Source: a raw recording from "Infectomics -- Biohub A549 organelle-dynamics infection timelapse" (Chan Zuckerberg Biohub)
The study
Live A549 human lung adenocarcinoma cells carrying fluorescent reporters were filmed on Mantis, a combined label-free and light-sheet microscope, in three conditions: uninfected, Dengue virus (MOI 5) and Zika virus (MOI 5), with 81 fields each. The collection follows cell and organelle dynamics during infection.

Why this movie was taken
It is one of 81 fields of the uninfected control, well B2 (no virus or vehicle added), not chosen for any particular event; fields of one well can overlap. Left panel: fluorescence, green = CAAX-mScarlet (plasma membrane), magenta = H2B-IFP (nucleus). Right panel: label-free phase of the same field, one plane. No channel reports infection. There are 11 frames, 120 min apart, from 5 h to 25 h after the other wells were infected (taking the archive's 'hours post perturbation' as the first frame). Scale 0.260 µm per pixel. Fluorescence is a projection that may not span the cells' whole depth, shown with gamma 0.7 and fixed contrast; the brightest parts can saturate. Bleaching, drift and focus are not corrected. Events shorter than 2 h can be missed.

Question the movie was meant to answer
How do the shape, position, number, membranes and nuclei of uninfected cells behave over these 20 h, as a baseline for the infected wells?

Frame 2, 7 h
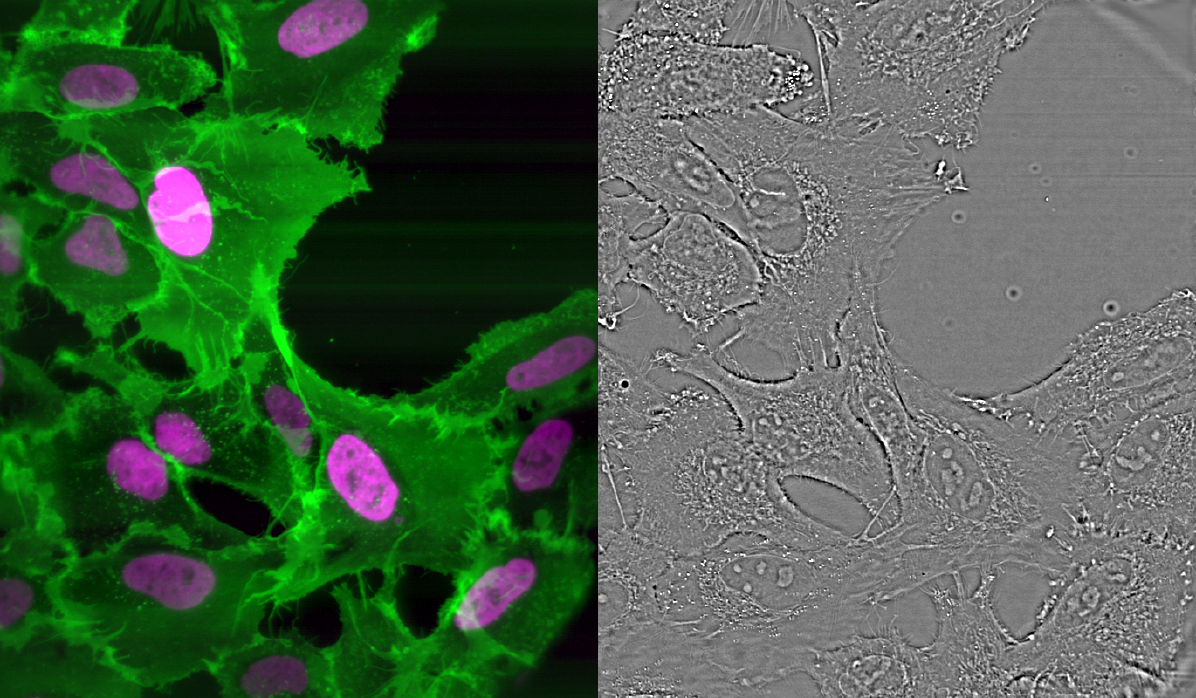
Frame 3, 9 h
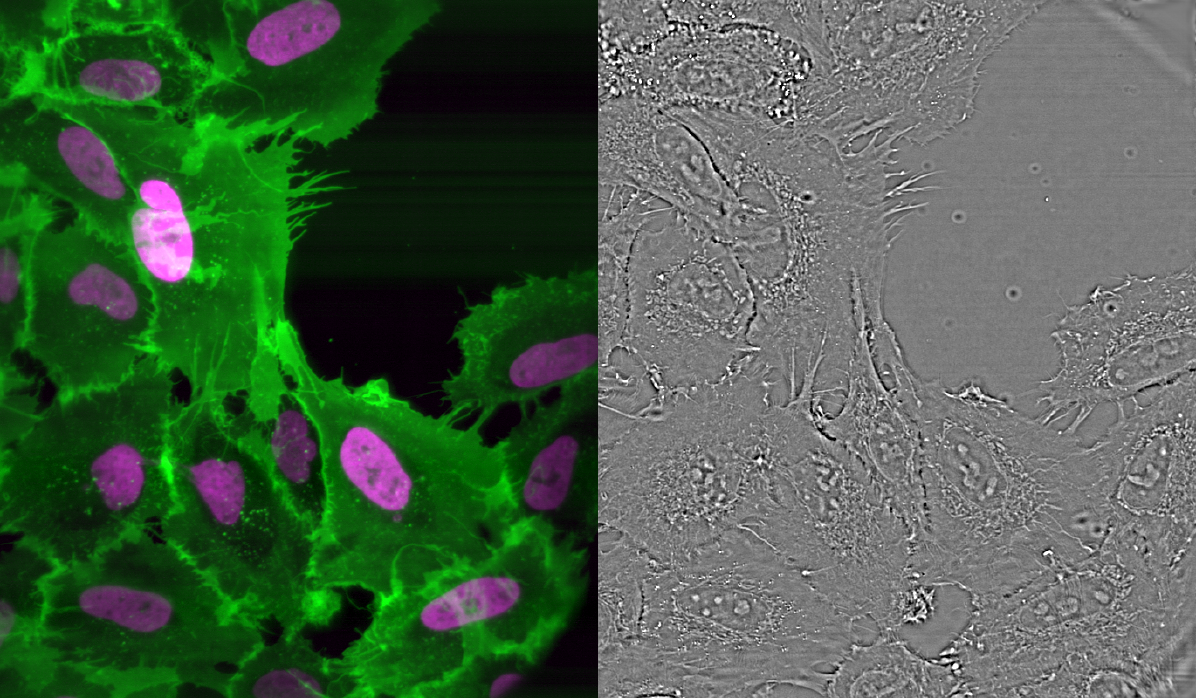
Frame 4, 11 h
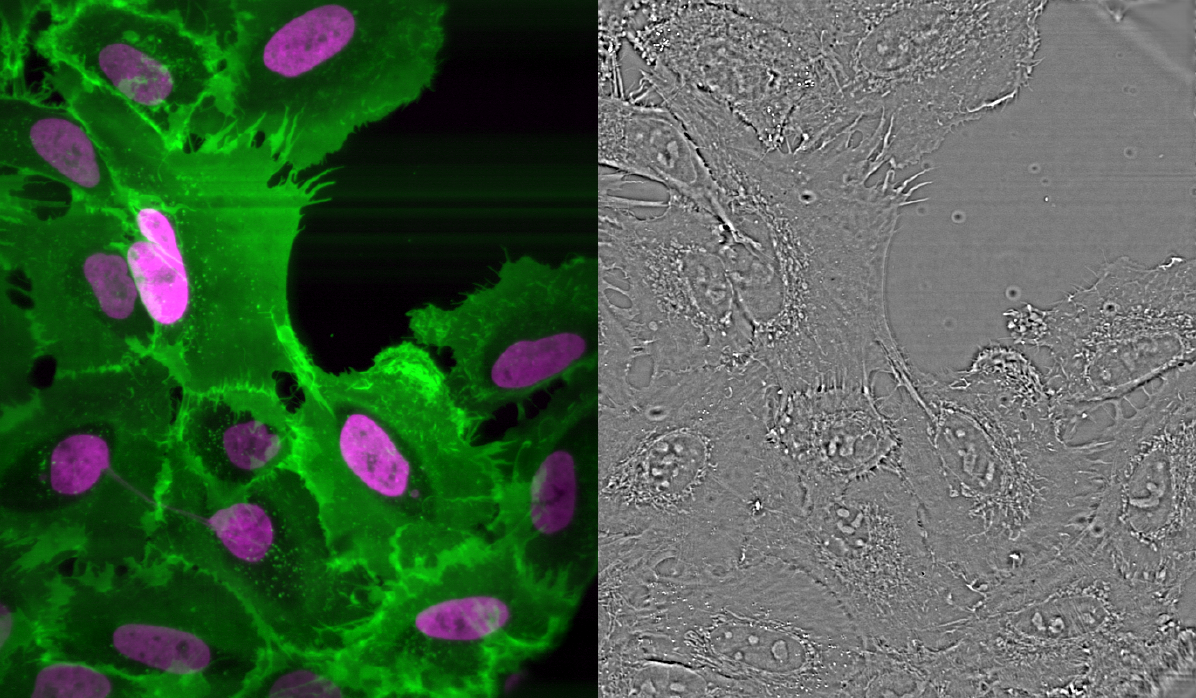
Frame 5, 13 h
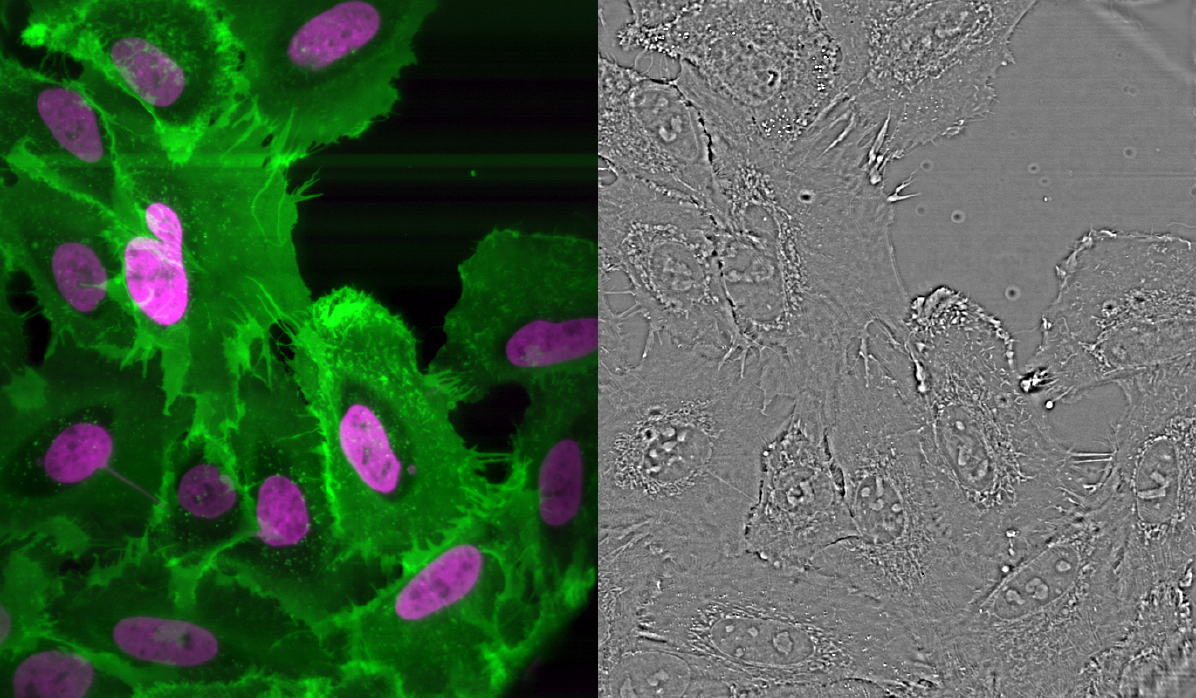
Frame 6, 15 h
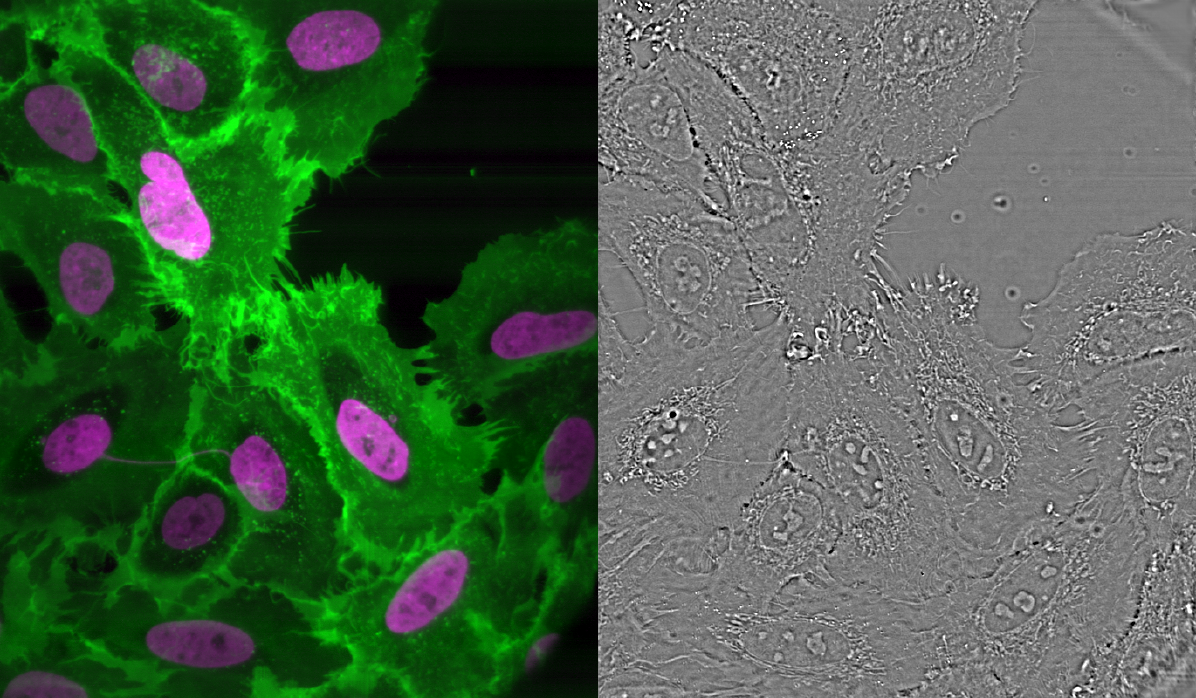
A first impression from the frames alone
Apparent cytokinesis reversal about 14 h after division, following a long-lived chromatin bridge. Seen: two nuclei replace one by 7 h. An H2B thread joins them from 9 h to 19 h, with a CAAX border between the cells and a phase-dense body on or close to the thread at that border. Between 19 and 21 h the border disappears, the nuclei approach from about 52 to 23 µm, and by 23 h they abut in one spread cytoplasm. Known: unresolved bridges can delay abscission and lead to furrow regression. Inference: the intercellular canal stayed open for most of the observed period and then widened late, after both daughters had respread as apparently separate interphase cells. The delay and the fast nuclear approach are the unusual parts. Cell-cell fusion, or one cell lying over the other, would look similar at 2 h sampling.

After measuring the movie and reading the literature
Sister cells tied by DNA merge hours later
In uninfected lung cancer cultures, two of two daughter pairs found with a long-lasting DNA thread between them first spread out as separate-looking cells and then, half a day or more after division, lost the border between them so that their nuclei came to lie together in what looks like one cell.

The tests that would settle this, dye passage between the halves, a canal marker and the full-depth stack, could not be run. What follows is two of two long-lived bridged pairs found in six fields, both in one uninfected well.

A cell divided between 5 and 7 h. From 9 h an H2B thread joined the daughter nuclei, while each daughter spread and a bright CAAX border formed between them. The nuclei moved up to 54.8 µm apart. To a membrane marker alone they would be ordinary neighbours.

At 15 and 17 h the border was unbroken, with the thread crossing it and a phase-dense body within 0.3 µm of the thread. At 19 h a 10.4 µm stretch starting close to the crossing had lost its ridge while the upper border stood, and the body was 2.9 µm off the thread. The first reader put the loss between 19 and 21 h; opening had begun by 19 h, 10-14 h after division. By 21 h the nuclei were 22.1 µm apart instead of 50.8, and at 23-25 h they abutted. CAAX between them was 1.1-1.5 times its ends, against 3.7 or more across upright membranes in another field. Mitochondria-like texture surrounded both nuclei.

Some measurements weaken this. A 2.3 µm dip also occurred in the border at 11 h. Row-wise peaks of 1.3-2.5x remained in most rows at 21 h, probably vesicles by eye. The controls test upright membranes, not one cell lying flat over another; against that rival stand the single organelle zone and the lack of a second outline. The fluorescence is a projection that may miss depth and the phase is one plane, so processing could hide a flat border, though it could not create the thread or the 28.7 µm nuclear approach. Drift was under one pixel.

In field_B_2_005008 a pair born at 7-9 h carried a thread in most frames to 23 h, kept a membrane peak of 3.8x at 23 h, and had abutting nuclei with 1.17x at 25 h. This rests on one final frame. No comparable thread was found in four other fields among longer hits, and fields overlap.

The best reading is late regression of cytokinesis held open by a chromatin bridge. Seen are the thread, the loss of the border and the nuclear approach. The open canal, shared cytoplasm, causal role of the bridge and force on the nuclei are inferred; fusion after abscission is not excluded.

The phenomenon is known: Pampalona and colleagues filmed bridged mammary cells becoming binucleate 4.6-12.0 h after anaphase. What remains is spontaneous occurrence in untreated A549, one record of where the border opened, and timing at or perhaps past that range. For this archive it is a caution: binucleate cells in infected wells need a division history before being called virus-induced fusion.

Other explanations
1. Abscission completed, then sisters fused (about 10%). For: two spread, separate-looking cells with a border. Against: the thread crosses the border throughout and the gap begins close to it in the main pair. Not formally excluded; for the second pair location was not seen.
2. One sister slid over or under the other (about 8%). For: projection and 2 h steps; overlap is common here; a flat overlap need not give a CAAX peak between nuclei, so the 1.1-1.5x values do not by themselves exclude it; row-wise peaks up to 2.5x remain at 21 h. Against: no second outline in the images, and one organelle zone around both nuclei in phase.
3. Mistracked neighbour (about 2%). Against: matching bright H2B and a connecting thread in frames 3-8. Stronger for the second pair, with one final frame.
4. Drift or repeated frames: excluded. Bleaching would not remove one border and leave neighbouring ones bright.

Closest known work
Nearest, opened: PMC3343085, Pampalona 2012. H2B-GFP filming of bleomycin-treated human mammary epithelial cells for 22 h: 3 of 14 bridged cells became binucleate 4.6-12.0 h after anaphase by furrow regression with persistent bridges; strings lasted to 21.3 h. Same: long-lived string, late regression, binucleation. Differs: induced bridges, other cell type, H2B label only in the filming described. Left as new: two cases in untreated A549, a membrane record of where one border opened, a nuclear-distance series, and timing at or perhaps past that range.
PMC12217976 (opened at passages): names furrow regression with binucleate progeny as an outcome of unresolved bridges, citing Steigemann 2009 (not opened).
PMC12528419 (opened at passages): bridged nuclei are under tension; a possible force for the nuclear approach, untested here.
PMC8160109 (opened at passages): review; canal destabilisation gives binucleate cells.
PMC13743039 (search abstract only): worm lem-3 mutants, unresolved bridges give binucleate syncytia.

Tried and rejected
Drift, repeated frames and saturation as causes: rejected. Bridge tension as sole cause of the nuclear notch: not supported, a growing phase vacuole sits in it. H2B totals as a DNA-content test: not used, since the signal fades over the movie and is projected. Row-wise border peak: confused by nearby membranes and vesicles and still 1.3-2.5x in most rows at 21 h, so replaced before merger by a path-following measure, which was not run on 21-25 h. Automatic thread search: mostly false hits at nuclear rims and overlaps; longer hits checked by eye; it missed the visible 9 h thread of the main pair.

